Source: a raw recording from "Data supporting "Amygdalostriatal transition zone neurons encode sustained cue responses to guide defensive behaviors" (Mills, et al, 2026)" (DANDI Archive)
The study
The amygdalostriatal transition zone (ASt) lies between the amygdala and the tail of the striatum and contains neurons expressing the dopamine receptor genes Drd1a or Drd2. The authors imaged calcium in either population in freely moving mice, during a reward-tone and shock-tone task or contextual fear conditioning, to ask how ASt neurons represent threat and reward cues and how this relates to defensive behaviour.

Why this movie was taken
It is one recording of many, not chosen for what it shows. A male Drd2-Cre mouse (J907) is in the unconditioned (control) context on day 4 of contextual fear conditioning. A one-photon head-mounted Miniscope images a calcium indicator (not named) in Drd2-expressing ASt neurons; it brightens when a neuron is active. Left: fluorescence, mostly out-of-focus glow. Right: local change from each pixel's baseline (30th percentile in the clip), smoothed, diffuse background subtracted; active cells are bright spots, paired light and dark edges residual motion. The clip lasts 59.57 s (178 frames, about 0.34 s apart, each averaging 5 raw frames), starting 85 s into the recording. Motion-corrected by the authors; bleaching not corrected. No stimuli are logged; behaviour is not shown. Scale not recorded; the picture may be rotated or mirrored.

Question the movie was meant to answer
Which Drd2 neurons, if any, change their calcium signal in the control context, when, and for how long?

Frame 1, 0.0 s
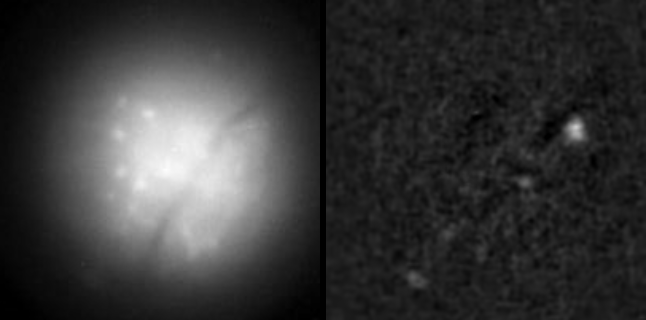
The ASt neurons in view express Drd2, the Gi-coupled D2 dopamine receptor, so they probably resemble the indirect-pathway spiny projection neurons of the neighbouring tail striatum: GABAergic cells held near a hyperpolarised rest that fire only when enough excitatory input converges on them. In striatum generally, D2 signalling lowers their excitability. When such a cell fires, voltage-gated channels admit calcium, the indicator brightens, and the signal outlasts the spikes as calcium is buffered and pumped out. Each transient therefore reports a recent burst rather than single spikes. With no logged stimulus in this control context, the recording probes ongoing activity against which threat responses can be judged.

Activity is sparse at the start. One neuron near the end of the dark band crossing the tissue, probably a blood vessel, is well above its baseline; its calcium may already be falling from a burst before the clip. A second cell, beside the band near mid-field, and a third at the dim periphery are only weakly elevated. The cluster of bright cell bodies across the band barely registers in the change signal, so those cells sit near baseline; their steady glow could reflect high indicator expression or resting calcium, not current firing.

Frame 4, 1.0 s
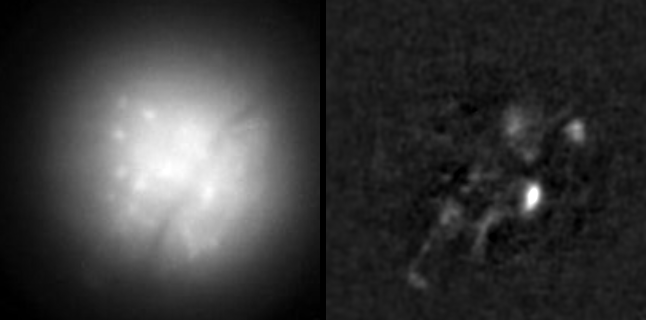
A Drd2 neuron beside the vessel-like band fires a new burst. Its signal is barely lifted at 0.3 s, then climbs steeply through 0.7 s and is highest at 1.0 s, when its compact, slightly elongated body also stands out in the raw fluorescence. Most of that rise takes about 0.7 s, so several closely spaced spikes probably admitted calcium faster than the cell could clear it; indicator lag and the averaging of neighbouring frames stretch the onset, so the spiking itself may have been shorter. This cell sits just next to the weak mid-field spot noted earlier, so that spot may be a neighbour or part of the same cell.

The neuron at the band's end loses about a quarter of its signal, consistent with clearance after an earlier burst, while the peripheral cell stays weakly elevated. A hazier patch across the band brightens from 0.7 s, perhaps deeper, out-of-focus neurons or neuropil active together. The thin streaks that appear along the band more likely reflect slight tissue or vessel movement than firing.

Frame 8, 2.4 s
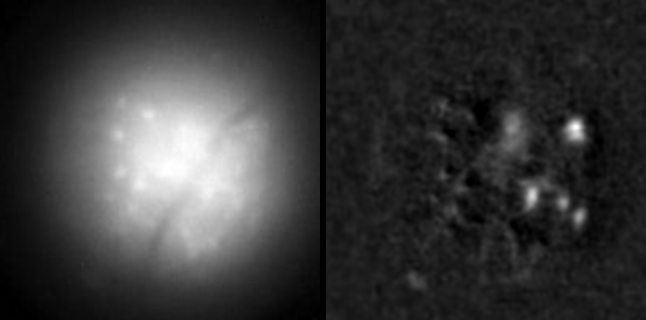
Activity passes from one Drd2 neuron to others nearby. The mid-field cell stays near its peak until about 1.3 s, then fades steadily but is still clearly raised at 2.4 s. Its fall is slower than its rise, as expected once spiking drops and calcium is buffered and pumped out while the indicator unbinds.

Two compact cells on its far side from the vessel-like band are barely detectable at 2.0 s and distinct by 2.4 s. Their near-simultaneous onset could reflect shared excitatory input; in dorsal striatum, neighbouring spiny neurons often fire together, but one coincidence cannot establish that here. The neuron at the band's end also brightens from 1.7 s, so its earlier decline was interrupted, probably by renewed spiking.

The hazy patch persists and spreads slightly, consistent with unresolved deeper cells or neuropil. The streaks along the band fade, which fits tissue movement, while the peripheral cell stays weakly elevated.

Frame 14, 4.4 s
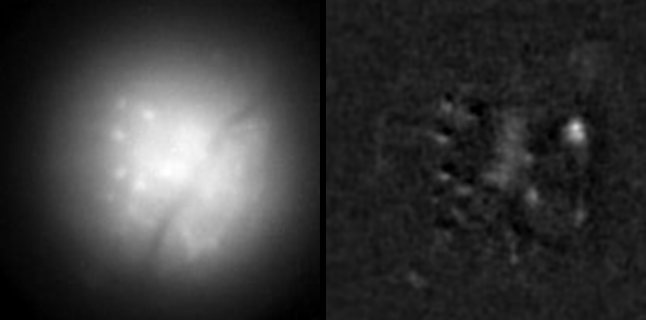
Most of this Drd2 group falls quiet while one neuron stays active. The two cells beyond the band both peak near 2.7 s and then fade: the weaker, nearer one is lost by about 3.7 s, while its stronger partner is barely visible at 4.4 s. Their similar rise and decline fits a brief shared drive; the nearer cell halves in about 0.7 s and its partner in about 1 s, so a smaller load or slightly faster clearance lets it sink into the background sooner. The mid-field cell fades without a new rise, so it probably has not fired another large burst.

The neuron at the band's end loses only about a quarter of its 2.7 s level. Since its neighbours clear calcium within a few seconds, continued spiking probably sustains it, though slower local buffering is possible.

The hazy patch stretches along the band by 3.4 s, then weakens. A dark edge sharpens beside it at 3.4–3.7 s, so vessel movement or changing blood absorption may contribute as well as neuropil. Paired edges at the bright cluster suggest motion, not firing.

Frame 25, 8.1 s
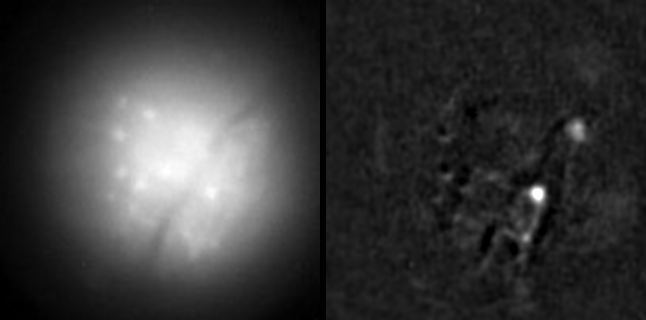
A Drd2 neuron beside the vessel-like band fires a strong, abrupt burst after several seconds of quiet. The mid-field cell keeps clearing calcium and is faint by 6.7–7.4 s; from 7.7 s a compact, rounder body just beside it lights up, and by 8.1 s it outshines every other cell and stands out in the raw fluorescence. Its centre is offset from the earlier, elongated spot by far more than the tissue has shifted, so it is probably a close neighbour and not the same cell firing again. So steep a rise in under a second suggests dense, closely spaced spikes.

The neuron at the band's end brightens again from 5.7 s, peaks near 6.1 s almost as high as at 2.7 s, and then loses about 40% by 8.1 s. Renewed spiking, and not only slow clearance, therefore kept its calcium up. Its two lobes could be two touching cells. The weak peripheral cell sinks to baseline.

The hazy patch also fades. Paired light and dark edges now line the band, so the streak trailing from the bright cell is more likely vessel or tissue movement than an active dendrite.

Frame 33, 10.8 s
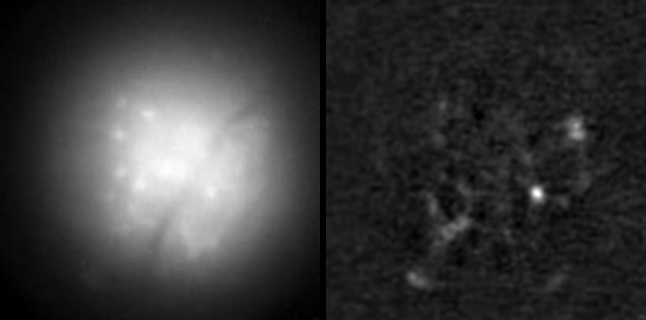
The Drd2 neuron beside the mid-field cell completes its strong burst and begins clearing the calcium. Its raw fluorescence grows by nearly half again between 8.1 and 8.8 s, holds close to that peak until about 9.1–9.4 s, and is down by more than half at 10.8 s, though it remains the brightest cell. A rise and plateau lasting about a second and a half suggest that spiking continued after the steep onset, or that a large calcium load took time to leave the indicator. The cell body stays put while the motion edges around it change and fade, so the transient itself is firing.

The streak trailing from this cell outlasts much of its dark flanking edge and is still visible at 9.4 s, so an active process is somewhat more plausible than I allowed, although vessel movement remains possible.

The neuron at the band's end stays weakly raised in two lobes, without a clear new burst. The peripheral cell, at baseline by 9.8 s, brightens in every frame from 10.1 to 10.8 s at the place it occupied at the start. It is probably firing, but the tissue shifts at the same time, and faint haze across the band remains ambiguous for that reason.

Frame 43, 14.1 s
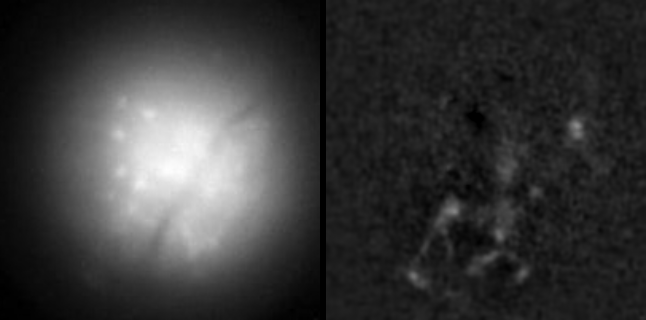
A brief burst in the rounder Drd2 neuron of the pair beyond the vessel-like band interrupts the neighbouring mid-field cell's recovery. The rounder neuron rises within one frame at 11.1 s and is almost gone by 12.5 s, halving in about 0.7 s exactly as it did at 2.7 s. Its elongated partner stays at baseline, so the two do not always share their drive. A faint bridge to the bright mid-field cell appears with it and fades with it; scattered light or a process could explain this. The mid-field cell itself clears most of its calcium without another burst and is faint by 14.1 s.

The peripheral cell peaks at 11.1–11.4 s and then declines smoothly, keeping about three quarters of its signal at 14.1 s. That long, steady decay supports calcium entry in a neuron that clears slowly, probably one out of focus. The neuron at the band's end brightens in both lobes at 11.4–11.8 s, then fades, consistent with renewed spiking. Diffuse signal grows nearby at the same time, so deeper cells or neuropil may be active, although a focus shift could contribute.

On the cluster side of the band, a rounded body appears at 13.1 s, with a thin extension toward the peripheral cell, and strengthens by 13.5 s. It could be a neuron and its dendrite, but curved edges nearby at 14.1 s leave this uncertain.

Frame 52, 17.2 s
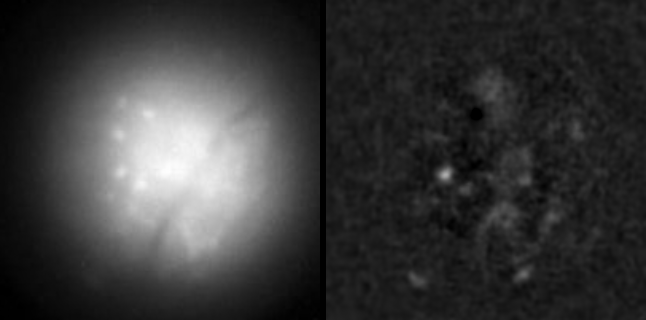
A Drd2 neuron in the bright cluster now fires, the first clear transient from a group that had stayed near baseline. Its body is barely raised at 15.5 s, distinct at 16.2 s, strongest near 16.5 s and about a quarter lower at 17.2 s. Small dark edges beside the cluster cells at 14.8–15.5 s show tissue movement, but they are largely gone as this compact body brightens without a matching dark partner, so calcium entry during a burst is the better explanation. Its steady glow earlier was therefore compatible with a quiet, excitable cell.

The neuron at the band's end fades from about 15.5 s and is faint by 16.8 s, so its renewed spiking has probably stopped. The rounded body seen at 13.5 s keeps fading smoothly until about 16.8 s, as a calcium transient would, so it probably fired; its extension splits and dissolves as the tissue shifts near 15 s, so I cannot call that a dendrite. The peripheral cell also goes on declining. Another cluster cell appears as a round dark spot; its calcium may be below its clip baseline, though displacement could contribute. Diffuse patches remain ambiguous.

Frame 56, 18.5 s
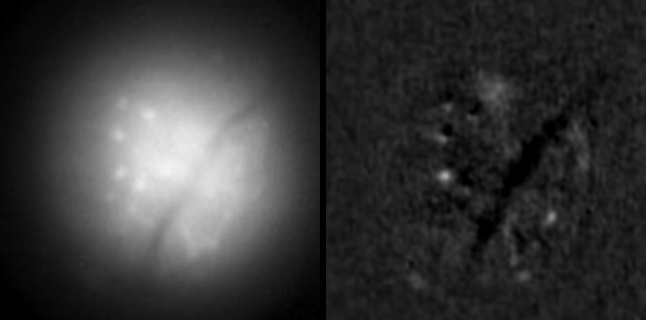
Two Drd2 neurons across the vessel-like band from the cluster fire almost together. The nearer one is still at baseline at 17.2 s, bright by 17.5 s, peaks near 17.8 s and is much dimmer by 18.5 s. It halves in about a second, a smooth fall like that of other briefly active cells here, so ordinary calcium clearance explains it without a focus shift. A second cell, in the outer tissue, rises from 17.2 s, is highest near 17.5 s and has lost about half by 18.5 s. Their onsets within about a third of a second could reflect shared input, but one coincidence cannot establish that. The active cluster neuron loses signal more slowly, consistent with calcium clearance without a clear second burst.

The band darkens from 18.2 s and by 18.5 s forms a continuous strip, also sharper in the raw fluorescence, while the whole field dims by about 4%. A vessel moving into focus, or absorbing more light as its blood volume changes, fits better than many neurons falling silent along that line. Paired edges appear at other cluster cells while diffuse patches near the band disappear. The earlier round dark spot gains a bright rim too, weakening my suggestion of lowered calcium.

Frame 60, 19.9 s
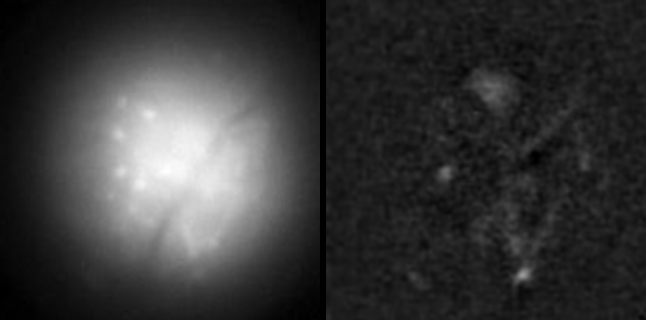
The outer Drd2 neuron, across the vessel-like band from the cluster, fires a second burst before it has cleared the calcium of its first. It holds a weak plateau at roughly half its earlier peak from 18.5 to 19.2 s, then its raw fluorescence more than doubles between 19.5 and 19.9 s, making it the brightest compact spot. The plateau may mean that sparse spiking bridged the two bursts, and the abrupt step fits a new run of closely spaced spikes. A faint dark edge beside it means movement may add a little.

The band loses its darkening over about a second, so that change was reversible, as expected of a focus shift or passing blood-volume change. The rim and dark spot in the cluster vanish with it, so displacement, not lowered calcium, now best explains them. The cell that peaked at 17.8 s keeps fading without rebounding as the band recovers, as expected of genuine calcium clearance. The active cluster neuron dims slowly but remains raised.

A hazy patch beyond the cluster strengthens while the motion edges fade, favouring deeper cells or neuropil. Fainter haze near the newly active neuron emerges as the tissue settles and remains ambiguous.

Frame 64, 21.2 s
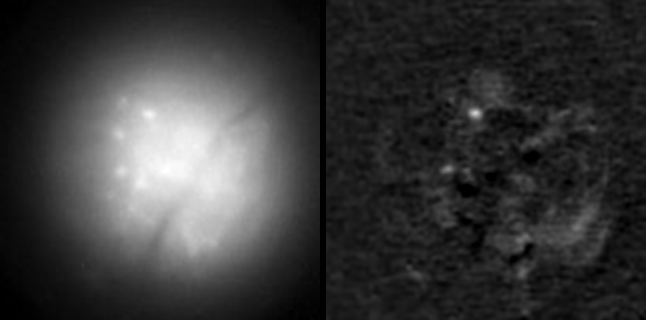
A second Drd2 neuron in the bright cluster probably begins to fire as the earlier active cells lose calcium. Its body is barely raised at 20.2–20.5 s, clearer at 20.9 s and the brightest compact spot at 21.2 s, when it also gains brightness in the raw fluorescence. Nearly all of that gain comes in the last third of a second, so an abrupt burst fits better than a gradual build-up of spikes. It has no strong dark partner, which argues against simple displacement, but tissue movement starts from 20.5 s and a focus change could add to the rise.

The outer neuron holds its peak until about 20.2 s and then falls to about half by 21.2 s. Spiking has probably stopped, though dark edges growing beside it may exaggerate the drop. The first cluster neuron also weakens, while a neighbouring cell turns dark and blurs in the raw view, more likely moving out of focus than falling silent.

The broad haze appearing across the band from 20.9 s comes with these edges, so I would not call it population firing.

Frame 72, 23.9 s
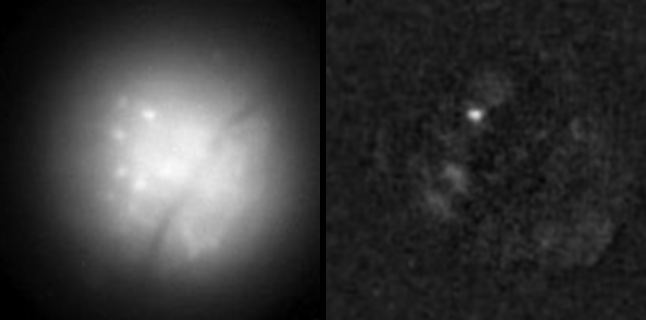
The second cluster neuron sustains its calcium signal, and this now looks like genuine firing. Its compact body peaks near 21.5 s, dims only modestly by 22.9–23.6 s and is still the brightest cell at 23.9 s. Because it outlasts the tissue movement, a focus shift can explain little of the rise. Other cells here lost most of their signal within a few seconds, so continued spiking probably keeps calcium entry close to clearance, although a large initial load leaving slowly could look similar.

Tissue movement is strongest around 21.5–22.5 s, then settles by 23.6 s. The neighbouring cell that had darkened and blurred returns sharply in the raw fluorescence without a transient, supporting its displacement rather than silencing. The broad haze across the band largely collapses with the edges, so most of it was movement. Two soft patches among the cluster cells remain after settling; they may be deeper neurons or neuropil, with the upper one already weakening at 23.9 s.

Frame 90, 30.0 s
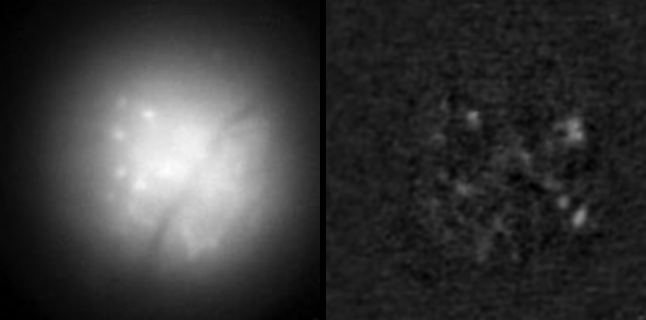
Activity shifts from the cluster to Drd2 neurons across the vessel-like band. The second cluster neuron rises again slightly at 25.6–26.3 s, stays strongly raised until about 26.9 s, then drops to a weak signal by 28.9 s, so spiking that sustained its calcium has probably waned. From 25.9 s its signal extends to one side; a proximal dendrite, an adjoining cell or slight displacement could explain this.

The neuron at the band's end fires again, rising between 24.9 and 26.2 s, falling to about half by 28.9 s and recovering to a clear two-lobed signal at 30.0 s, which suggests repeated spiking. The whole field also brightens a little at 26 s, so a focus change may add to both small rises. Beyond the band, an elongated cell appears abruptly by 27.9 s and a smaller neighbour by 30.0 s. By position they are the pair active near 2.7 s. Their staggered onsets, like the rounder cell's burst without its partner at 11.1 s, argue against a single shared input driving both each time.

The band darkens at 26.9–27.9 s and largely recovers by 28.9 s, repeating the earlier reversible focus or blood-volume change. Several active cells dim together at 28.9 s, so a focus shift may contribute there. The soft cluster patches mostly fade.

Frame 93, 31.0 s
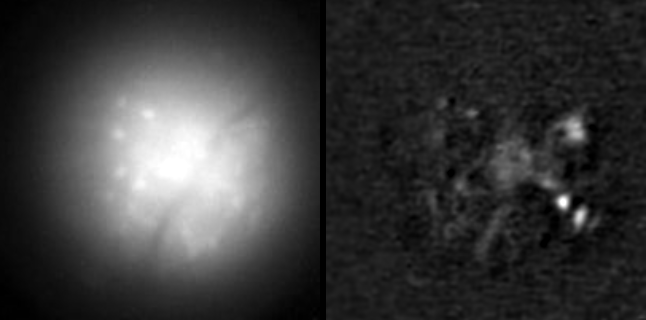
The paired Drd2 neurons beyond the vessel-like band now build calcium together. The smaller, rounder cell climbs in every frame from a weak signal at 30.0 s to the brightest in the field at 31.0 s, so spikes probably keep arriving faster than calcium is cleared. Its elongated partner, already active, brightens until about 30.6 s and then levels off. Their staggered onsets but overlapping rise leave room for partly shared excitation, so my argument against common input at 30.0 s was too strong.

The neuron at the band's end stays raised in two lobes and gains slightly, consistent with continued spiking, while a compact cluster cell fades.

Haze across the band grows with the central glow in the raw fluorescence, which could be deeper neurons or neuropil. However, dark patches deepen beside the active cells and a streak emerges along the band, so movement or a focus shift probably contributes, perhaps also to the faint sliver beside the elongated cell.

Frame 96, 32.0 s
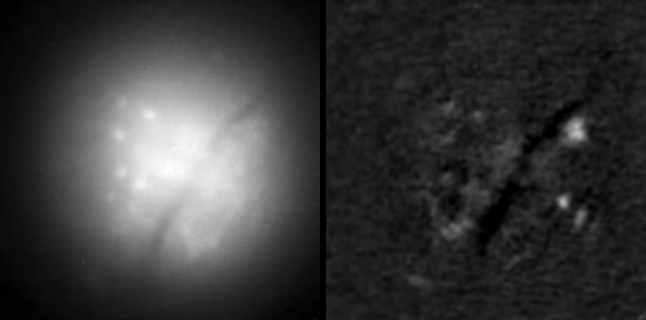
The paired Drd2 neurons beyond the vessel-like band stop building calcium and lose signal together. The rounder cell holds its peak to 31.3 s, then drops steeply by 32.0 s, while its elongated partner is already dimming at 31.3 s. Their spiking has probably waned. The rounder cell's fall is faster than the mid-field cell's, but it halves in about 0.7 s, just as it did after its bursts at 2.7 and 11.1 s, so its own quick clearance is enough to explain it even though the band darkens at the same moment. The neuron at the band's end barely changes in either lobe, so continued spiking probably maintains its calcium.

The band turns from a faint bright streak to a continuous dark strip by 32.0 s, again darkening over less than a second. A focus shift or a change in vessel volume would both fit. The central haze shrinks as the band changes and the whole field dims, favouring focus over neuropil firing. A lobed patch near the cluster end strengthens by 31.6 s and persists; it could be deeper neurons, but it is too indistinct to call firing.

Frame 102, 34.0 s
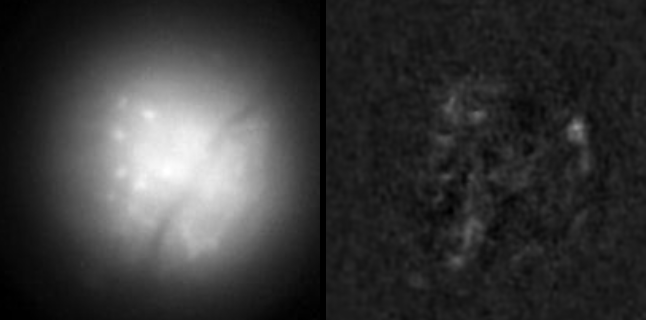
The paired Drd2 neurons beyond the vessel-like band finish clearing their calcium. The rounder cell is faint by 33.0 s and lost by about 33.3 s, while its elongated partner shrinks to a thin trace. Neither rebounds as the band recovers, so real clearance after spiking stopped explains their fall. The rounder cell cleared at this same pace after smaller bursts, so its short decline is probably a property of the cell, such as weaker calcium buffering or faster extrusion, and not a sign of a small load.

The neuron at the band's end still holds its signal in two lobes, dimming only modestly by 34.0 s. It stays raised both while the band is darkest, near 32.3–32.6 s, and after it clears, so continued spiking, probably waning, fits best. A faint tail beside it could be a process or displacement.

The band's darkening again reverses within about two seconds. A bright streak appears along its flank as the dark strip withdraws, favouring vessel or tissue movement over firing. The lobed patch fades in step, so it was probably movement too. Faint cluster spots with dark edges show no clear burst.

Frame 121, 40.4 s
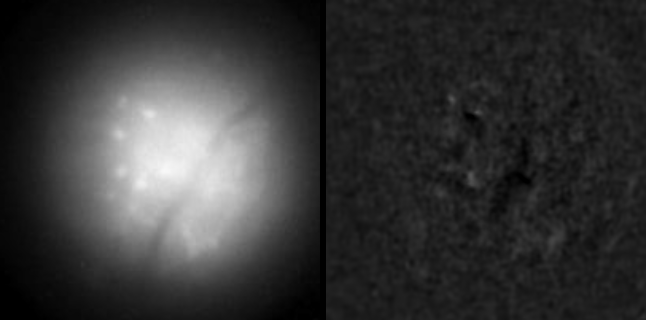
Two Drd2 neurons fire short bursts in turn, after which the population falls almost silent. The first, in the tissue beyond the vessel-like band, is a faint patch at 35.0 s, rises steeply to its peak at 35.7 s, outshines every other cell at 36.0 s and is lost by about 38.7 s. It brightens in place with no dark partner, while the tissue is fairly still, so calcium entry fits better than displacement. It halves in about a second, which suggests that spiking stopped soon after onset.

The second is the mid-field neuron beside the band. Absent at 37.0 s, it stands out by 37.7 s, halves in about a second and is a faint trace by 39.4 s. Its position and elongated outline match the cell that fired at 1.0 s, not the rounder neighbour that burst at 8.1 s. A bright streak forms along the band at the same time, but it rises more slowly and stays separate from the cell, so movement does not explain the burst.

The neuron at the band's end loses its calcium steadily, becoming a faint remnant by 37.0 s and indistinct by 38.4 s. Its raised episode, lasting over 10 s, probably ends as its drive wanes. By 40.4 s only weak spots and dark edges remain, without a clear burst.

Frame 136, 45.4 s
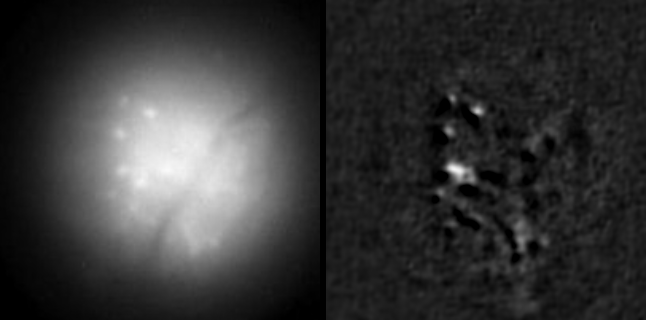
Activity probably returns to the bright cluster after the near-silence, in one or two adjoining Drd2 neurons. Their two-lobed signal is weak at 40.4 s, clear by 42.1 s, slightly lower at 43.8 s and higher again at 44.4 s. It stays raised while the tissue is fairly still and lacks a strong dark partner, so calcium entry fits, with renewed spiking probably producing the second rise. Its peak at 45.4 s is less certain, because dark edges now surround many cells and the cluster blurs in the raw fluorescence, so movement may exaggerate it.

Another cluster neuron becomes a compact bright spot by 43.1 s and persists, but its dark edge comes and goes, so a small transient and displacement are both possible. Beyond the band, a spot seen at 42.1 s is gone by 43.1 s, too fleeting to call firing.

The vessel-like band brightens along most of its length by 43.1 s and returns to background by 44.4 s, the reverse of its earlier darkenings. A temporary fall in blood absorption or a focus shift fits better than neurons firing along a line.

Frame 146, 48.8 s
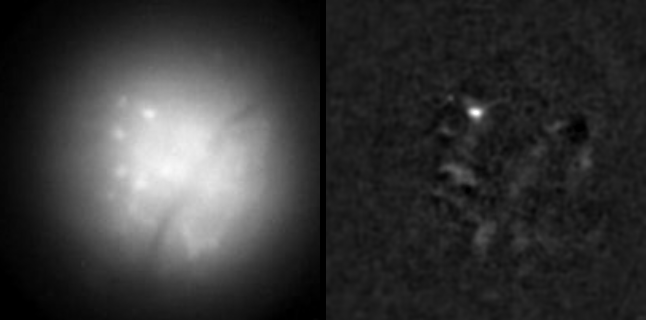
One Drd2 neuron in the bright cluster builds a calcium signal that is now convincing. Until 46.4 s a dark edge beside this cell left displacement possible, but it brightens from 47.1 s as that edge disappears, and it is still strong at 48.8 s with the tissue nearly settled. Calcium entry during a burst fits best, and spiking probably continues, since its signal has barely begun to fall.

The two-lobed cluster signal peaks near 46.1–46.4 s, then sinks to a soft patch as the surrounding edges fade. Movement therefore probably exaggerated that peak, although calcium clearance after earlier firing may contribute.

Across the vessel-like band, near the paired cells, a compact spot jumps from baseline within one frame at 47.1 s, halves in about 0.7 s and is almost gone by 48.1 s. That step and smooth decay match the short transients of its neighbours, and it lacks a clear dark partner, so a neuron probably fired briefly. The band switches from a bright streak to a dark strip around then, so a focus change could have altered its size, but hardly its time course. The band largely recovers by 48.8 s.

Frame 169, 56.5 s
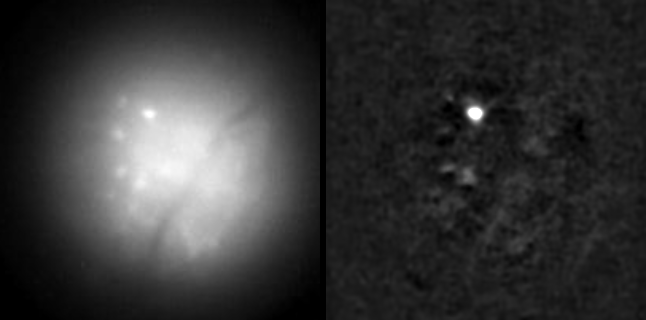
The convincing Drd2 cluster neuron fires again, twice, before its earlier calcium has cleared, reaching the highest signal of the clip in its second burst. Its signal is level from 48.8 to 51.8 s, steps up by about a quarter at 52.2 s and sinks back by 53.8 s, then doubles between 54.2 and 54.9 s and is only slightly weaker at 56.5 s, brighter in the raw fluorescence too. Continued sparse spiking probably held calcium up before denser bursts added more. Thin extensions beside the soma are clearest at 55.2 s and have mostly faded by 56.5 s while the soma stays near its peak. Light scattered from the soma should have lasted as long as the soma did, so proximal dendrites, which clear calcium faster, or a brief focus change fit better.

The adjoining soft cluster patch sharpens into a compact body by 50.1 s, persists to 53.8 s and then weakens, making modest firing more plausible than movement alone. Beyond the vessel-like band, the rounder neuron of the pair rises within one frame at 51.2 s and is nearly gone at 52.5 s, its usual brief transient, while its elongated partner stays quiet. The whole band brightens at 50.1 s and fades within about two seconds, again fitting a reversible focus or blood-volume change.

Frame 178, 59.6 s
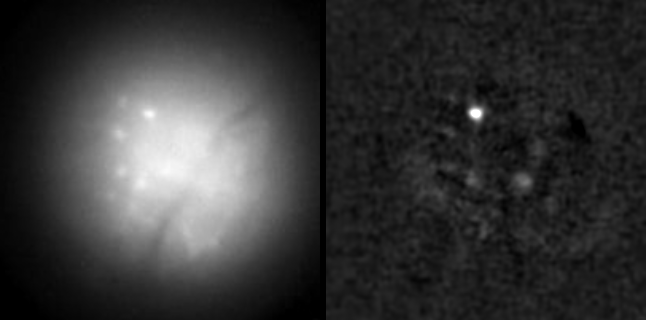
The strongly active Drd2 cluster neuron is clearing calcium slowly, without another burst. Its soma loses about a third of its raw signal from 56.5 s but is still the brightest cell at 59.6 s, over 12 s after its rise began, so either sparse spiking continues or a large calcium load is leaving slowly. The extensions beside it are gone by 57.6 s although the soma is still near 90% of its 56.5 s level; fast clearance in thin dendrites or a focus change could both explain that. The softer cluster cells also weaken, consistent with waning activity.

Beside the vessel-like band, a rounded body emerges from haze at 58.6–59.2 s and is distinct by 59.6 s. A Drd2 neuron may be starting to fire, but a streak along the band at 58.6 s and a sharpening dark patch at the band's far end show movement, and the clip ends before any decay could confirm it.

Across this minute, individual neurons were active for between about one and a half and more than ten seconds, mostly at different times, with no convincing population-wide burst.

